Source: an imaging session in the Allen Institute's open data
# A 3.7 Hz rhythm builds in the inhibitory cells of visual cortex as a mouse winds down

About 38 minutes into an hour of training, this mouse stopped working for water. Its visual cortex had begun to change at least ten minutes earlier. The inhibitory network was breaking into bursts of large, regular waves, nearly four per second, which eventually filled a third of the time the animal sat still. A change on the screen, once the cue to lick, now became a trigger for these bursts.

The bursts sorted the inhibitory cells. Those most excited by running quietened, while a smaller set became more active and followed the beat. Yet the population went on registering changes, and went on signalling which pattern was on the screen, down to which stripes were black and which white. The state of the circuit changed greatly while its description of the stimulus held.

## The circuit and the experiment

Inhibitory neurons in the primary visual cortex control when, and how strongly, their excitatory neighbours fire. From other work, parvalbumin cells deliver fast inhibition near the cell body, somatostatin cells inhibit dendrites, VIP cells mainly inhibit other inhibitory cells, and Lamp5 cells supply slow inhibition in the top layers. Their input reflects both the visual scene and the animal's arousal.

In this six-month-old male mouse, the calcium indicator jGCaMP8s was targeted to all inhibitory classes, so no cell's class is known. Two-photon imaging followed 819 cells, 9.5 times per second, in eight planes 400 µm wide. The four "upper" planes lay 40 to 164 µm down, roughly layer 1 and upper layer 2/3. The four "deep" planes lay 228 to 360 µm down, reaching towards layer 4. The mesh of inhibitory axons and dendrites between the cells, the neuropil, gave a pooled signal of its own. Cell counts refer to activity left after subtracting all of that surrounding glow, and sizes are in standard deviations (SD) of each signal.

The mouse was in the first stage of a standard change-detection task (Groblewski et al., 2020). A stationary striped grating stayed on the screen until it turned by 90°, and a lick within a second earned water. Each of the two orientations came in two phases, with black and white exchanged. There were 284 gratings, lasting a median of 9.5 s.

For the first 15 minutes the mouse licked impulsively. It caught 79% of changes, but also licked at about 56% of comparable moments without one. Between minutes 27 and 38 it was most discriminating, at 59% against about 12%. Then it quit, answering only 2 of the remaining 125 changes that required a lick. Its running was slow, about 5 cm/s, and mostly accompanied licking.

## The rhythm builds while the mouse is still working

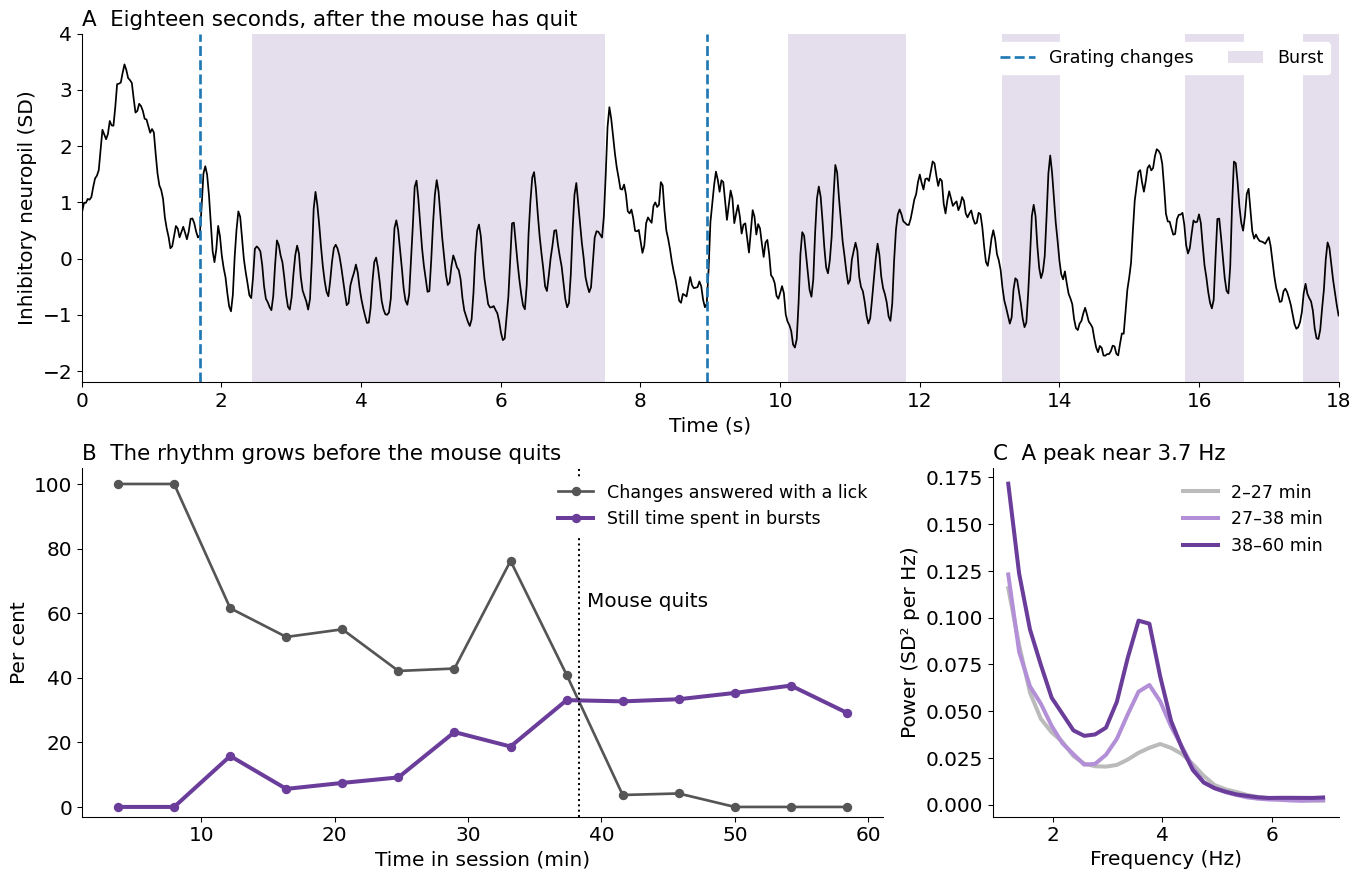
The deep inhibitory neuropil produced 430 bursts, counted as stretches of strong rhythm lasting at least three quarters of a second. The typical burst lasted about a second and the longest 5.4 s; panel A includes one of the longest. The median frequency was 3.7 Hz, slowing from 3.9 Hz early in the session. Each wave rose in about 105 ms and fell in about 155 ms. The waves were large: one swing was about 80% of the size of the neuropil's average response to a grating change.

Bursts filled 8% of the mouse's still time before minute 27, 23% between minutes 27 and 38, and 34% afterwards (panels B and C). They filled only 4% of running time. The rhythm was not a sign of having quit, since it had tripled during the mouse's most discriminating stretch. Bursts also grew likelier the longer the mouse had been still, and longer rests account for the rise after quitting, but not for the earlier one. Between 1 and 8 s after the last movement, bursts filled 7%, 23% and 21% of the time in the three periods.

Cell bodies took part at every depth. In all, 422 cells (52%) rose and fell with the waves, including 65% of deep cells and 38% of upper cells. The share is rough, because the neuropil carries the same rhythm: subtracting a fifth less of it gave 84%, and a fifth more 18%. Only 23 cells moved in opposition to the 422. This one-sidedness argues against brain movement from breathing, which should brighten some cells and dim others. The frequency is also real, and not a faster pulse such as the heartbeat disguised by slow imaging. Pairs of planes were scanned in turn, 26 ms apart, and each caught the wave about as much later in its cycle as 3.7 Hz predicts.

Other work describes a 3–5 Hz rhythm in mouse visual cortex that visual stimuli can evoke (Einstein et al., 2017), likened to human alpha waves and tied to the loop between cortex and thalamus (Nestvogel and McCormick, 2022). This is very probably the same rhythm. A plausible mechanism is that falling arousal lets thalamic cells slip into rhythmic firing, and each volley recruits cortical inhibition. The thalamus was not recorded here, and Einstein and colleagues found the rhythm at high and low arousal alike.

## An ignored change sets off a burst

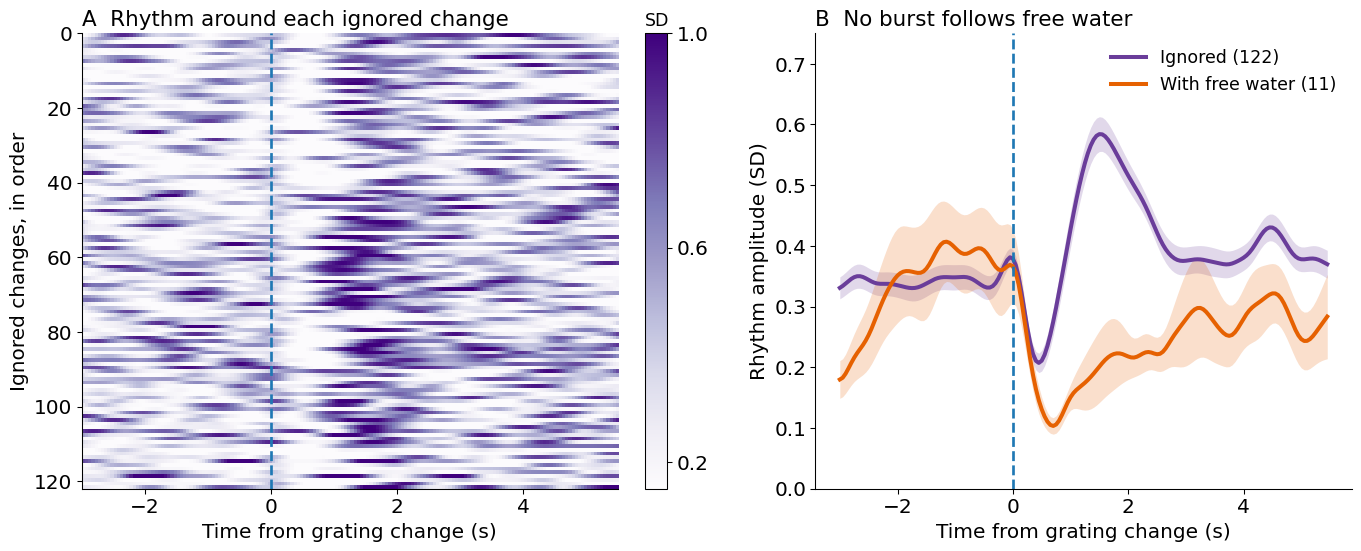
After the mouse quit, a grating change had two effects in sequence. It first interrupted the rhythm, whose amplitude fell by about 40% within half a second. The rhythm then rebounded, peaking at 1.5 s about 70% above its earlier level. A burst was under way 1.2 to 2 s after 79 of 122 ignored changes (65%), against 26% in an equal window shortly before them. The individual waves fell at different times on different trials. The stimulus therefore opened a window for the rhythm without setting its clock.

The task supplied a natural test. After every ten misses, a change came with a free drop of water. None of the 11 such changes after quitting was followed by a burst in that window (p < 0.001 against ignored changes). The rhythm was still weak several seconds later. The mouse licked on all 11, so reward, movement and arousal cannot be separated.

Licking was not an absolute block, however. Between minutes 27 and 38, bursts followed 11 of 34 earned rewards and 11 of 24 misses, although the rhythm was about 30% weaker after the rewards (p = 0.03). Ignoring a change was not sufficient either: before minute 27, only 1 of 14 ignored changes led to a burst.

One reading is that a visual jolt is followed by a trough of activity, from which the circuit rings most readily when arousal is already low. Unexpected water would raise arousal enough to prevent this. Familiar gratings are known to evoke oscillations near 5 Hz (Gao et al., 2021), so growing familiarity is a rival explanation. But those oscillations are tightly locked to the stimulus, unlike these, and 63% of the bursts here began more than 2.5 s after any change.

## Bursts shift the balance among inhibitory cells

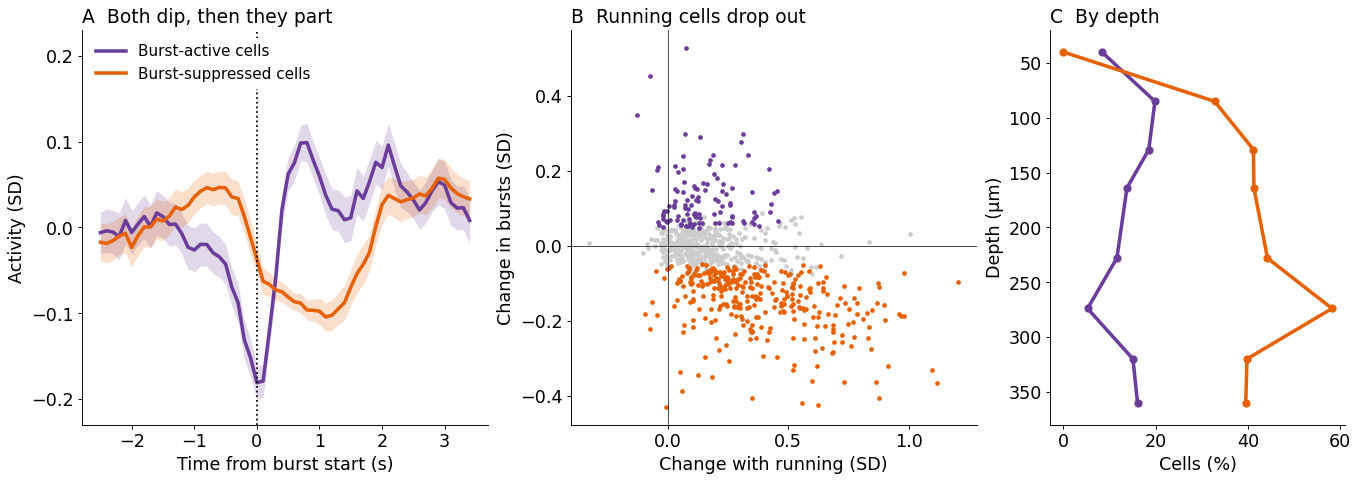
A burst was not a general rise in inhibition. Compared with other still moments, 321 cells (39%) were less active during bursts, typically dimming by about a tenth, and 111 (14%) were more active. Each cell's tendency was highly repeatable, correlating at 0.91 between separate sets of bursts. Both groups dipped as a spontaneous burst began. The burst-active cells rebounded within half a second, while the suppressed cells stayed low for about a second and a half (panel A, which shows bursts not used to choose the cells).

A cell's response to running predicted its side. Running excited 72% of all cells and suppressed 2%. The more it excited a cell, the further that cell fell during bursts (rank correlation −0.48, or −0.38 allowing for brightness, with the two measured in different parts of the session; panel B). Of the 82 cells most excited by running, 73 were suppressed in bursts and none was activated. The groups also differed in timing: 88% of burst-active cells followed the individual waves, against 40% of suppressed cells.

These are two ends of a continuum, and they are not mirror images. Most burst-active cells also rose with running, though by only a third to a half as much. They were commonest at 85 to 129 µm, where they made up about a fifth of the cells (panel C). At 274 µm they were only 5%, and 58% of cells were suppressed. The split survived without any neuropil subtraction, although deep burst-active cells then became rarer.

Bugeon et al. (2022) found a similar axis among molecularly identified cells viewing a grey screen. VIP, Sncg and most Lamp5 cells favoured running, whereas some parvalbumin and somatostatin types favoured an oscillating state, whose frequency their imaging could not resolve. Here the axis appears during a task and switches within single one-second bursts. A reasonable guess is that the suppressed cells include VIP cells that depend on acetylcholine, and that the burst-active cells include parvalbumin cells driven by each wave.

## Deep cells announce a change whether or not the mouse cares

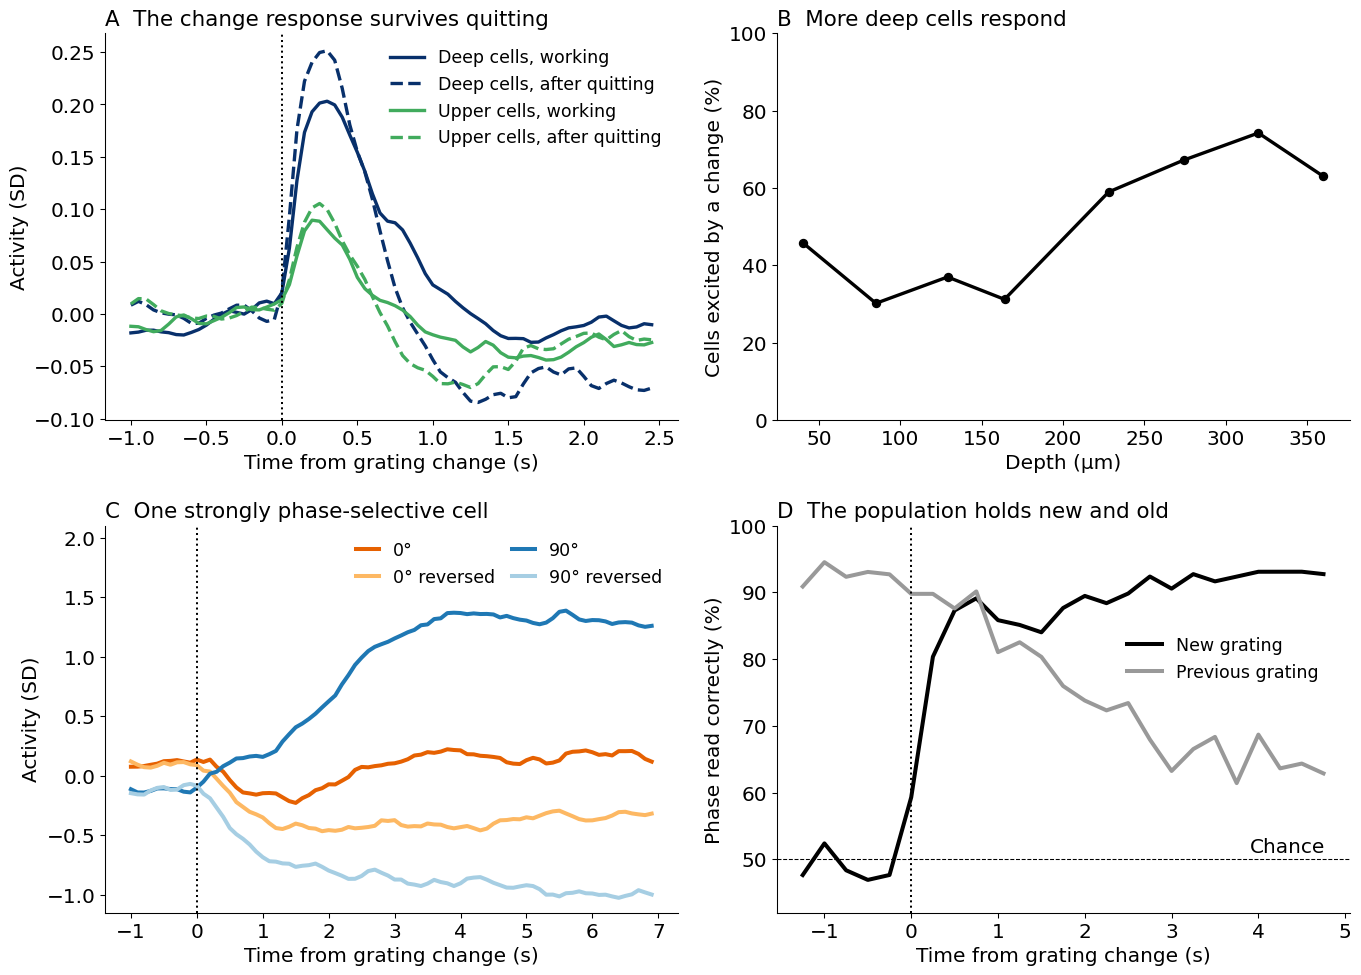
A grating change excited 412 cells (50%) and suppressed 34 (4%). With a milder neuropil subtraction, 77% counted as excited. The response reached half its height within about a tenth of a second, peaked at 0.2 to 0.3 s, and had halved again by about half a second.

Deep cells responded more often than upper cells, 66% against 35%, and their median response was three times as large (panels A and B). The gap remained among cells of similar brightness, at 74% against 35%. It fits the known anatomy, in which thalamic input enters around layer 4 and quickly recruits local inhibition.

The response was spread across many cells. The strongest tenth supplied 37% of the total. A typical excited cell stood out from its own background on only 12% of changes, against 5% by chance, a figure held down by imaging noise. The population average nevertheless rose on 87% of changes.

Quitting did not weaken this signal. It averaged 0.13 SD while the mouse worked and 0.15 SD afterwards (p = 0.08), and the same cells carried it (correlation 0.84). In the first 0.2 s, caught and missed changes evoked similar responses, 0.13 and 0.11 SD. A modest advantage for caught changes appeared when the window was extended to 0.45 s (p = 0.046), but by then preparation to lick could contribute.

The rhythm did not block the signal either. Changes arriving during strong rhythm evoked a rise of 0.17 SD, against 0.15 SD otherwise, though from a lower starting level. While the mouse was working it caught 46% of such changes and 57% of others, a difference too small to trust with these few trials. Earlier work found that the rhythm reduces visual responses (Einstein et al., 2017), but these inhibitory cells showed no such loss for a full-screen change. The mouse's failure to respond may have arisen beyond this early signal, although the excitatory cells that carry it onward were not recorded.

## Inhibitory cells hold the exact pattern for many seconds

After the brief shared response, cells settled at levels that depended on the grating. Between 2 and 5.5 s after a change, 386 cells (47%) distinguished among the four patterns. Orientation mattered to 234. More surprisingly, 267 distinguished a grating from its black–white reversal for at least one orientation. One deep cell, among the clearest cases, climbed for nearly four seconds under one grating and sank under its reversal (panel C).

Inhibitory cells are often described as broadly tuned, and most differences here were small. Together, though, the cells identified which of the four gratings was showing on 95% of held-out trials, where chance is 25%. Accuracy was still 93% at the end of gratings that had stood for more than 12 s. Stray light from the screen is an unlikely cause, because different cells preferred opposite phases and the dimmest plane scored only 34%.

The preferences outlasted the change in state. Of 98 cells with an orientation preference while the mouse worked, 93 leaned the same way after it quit. So did 139 of 165 phase preferences. The population pattern from the working period identified 90 to 95% of gratings in the later period, and the reverse. Even inside bursts, accuracy was 92%, against 91% in other still moments.

The cells also kept a trace of the previous grating. Its phase could be read correctly on 74% of trials 2 s after it had vanished, and on 63% at nearly 5 s, where chance is 50% (panel D). Lingering calcium may explain the first second. But the original activity pattern had faded by 2 s and then slightly reversed, which suggests adaptation, like an afterimage.

Phase preference would follow if a cell's inputs favour light or dark in one small part of the scene. That requires the eyes to rest in much the same position, and small eye movements may keep refreshing the signal. Gaze was not measured.

## The mouse's own movements recruit inhibition as strongly as the cue

While working, the mouse often began licking with no change on the screen, nearly always jerking the running wheel as it did so. Across 180 such bouts, 75% of cells became more active and 2% less. The population rose by 0.23 SD at its peak, compared with 0.16 SD after a real change. The rise began about 0.45 s before the first lick and about 0.3 s before the wheel moved. It depended little on vigour: bouts with a fourfold difference in wheel speed gave similar responses. Nor did it need licking. On 24 wheel movements without a lick, the population rose by 0.32 SD, and much the same cells took part (correlation 0.76).

Cells that responded strongly to changes tended to respond to the licking bouts too (rank correlation 0.45). But this activity was common at every depth, involving 67 to 87% of cells in each plane. Its early start suggests an arousal or motor-preparation signal, although unrecorded eye or face movements could come earlier still. In this mouse, a surge of inhibition in visual cortex could mean either that the screen had changed or that the animal was about to move.

## A cell's role matters more than its position

Among the 395 cells with the clearest signals, 89% of pairs fluctuated together, and distance weakened this only gently. Cells in neighbouring planes correlated at 0.20 when less than 50 µm apart sideways and at 0.16 when more than 300 µm apart. Correlation fell from 0.19 within a plane to 0.14 across more than 200 µm of depth.

Behaviour during bursts divided the cells more sharply. In the first 27 minutes, when bursts were still rare, the future burst-active cells already correlated with one another at about 0.2, as did the future suppressed cells. Pairs drawn from opposite groups correlated at only 0.09. The rhythm thus exposed a division that was already present.

Stimulus preferences were intermingled too. Close neighbours shared an orientation preference 53% of the time, barely above chance. The neuropil did show a smooth gradient of phase preference across the field, as the cortical map of visual space would predict, but cells followed it only loosely, with about 60% of preferences agreeing. The simplest explanation is that widespread inputs reach the whole patch, and each cell weights them according to its type and its own connections.

## What remains uncertain

This is one hour in one mouse, and calcium is an indirect measure of firing. The mouse quit only once, so satiety, drowsiness, familiarity and elapsed time all changed together. Without a pupil measurement, low arousal is an inference from behaviour. Deep cells also brightened slowly over the hour, which could reflect either activity or a drift in focus of under 5 µm. The upper planes were dimmer, and the 40 µm plane was very faint, so depth differences are firmer in direction than in size.

The most direct test of the account would be to identify these same cells molecularly. It predicts that the cells that rise during bursts and the cells that fall belong to different inhibitory types, intermingled in the same patch of cortex.

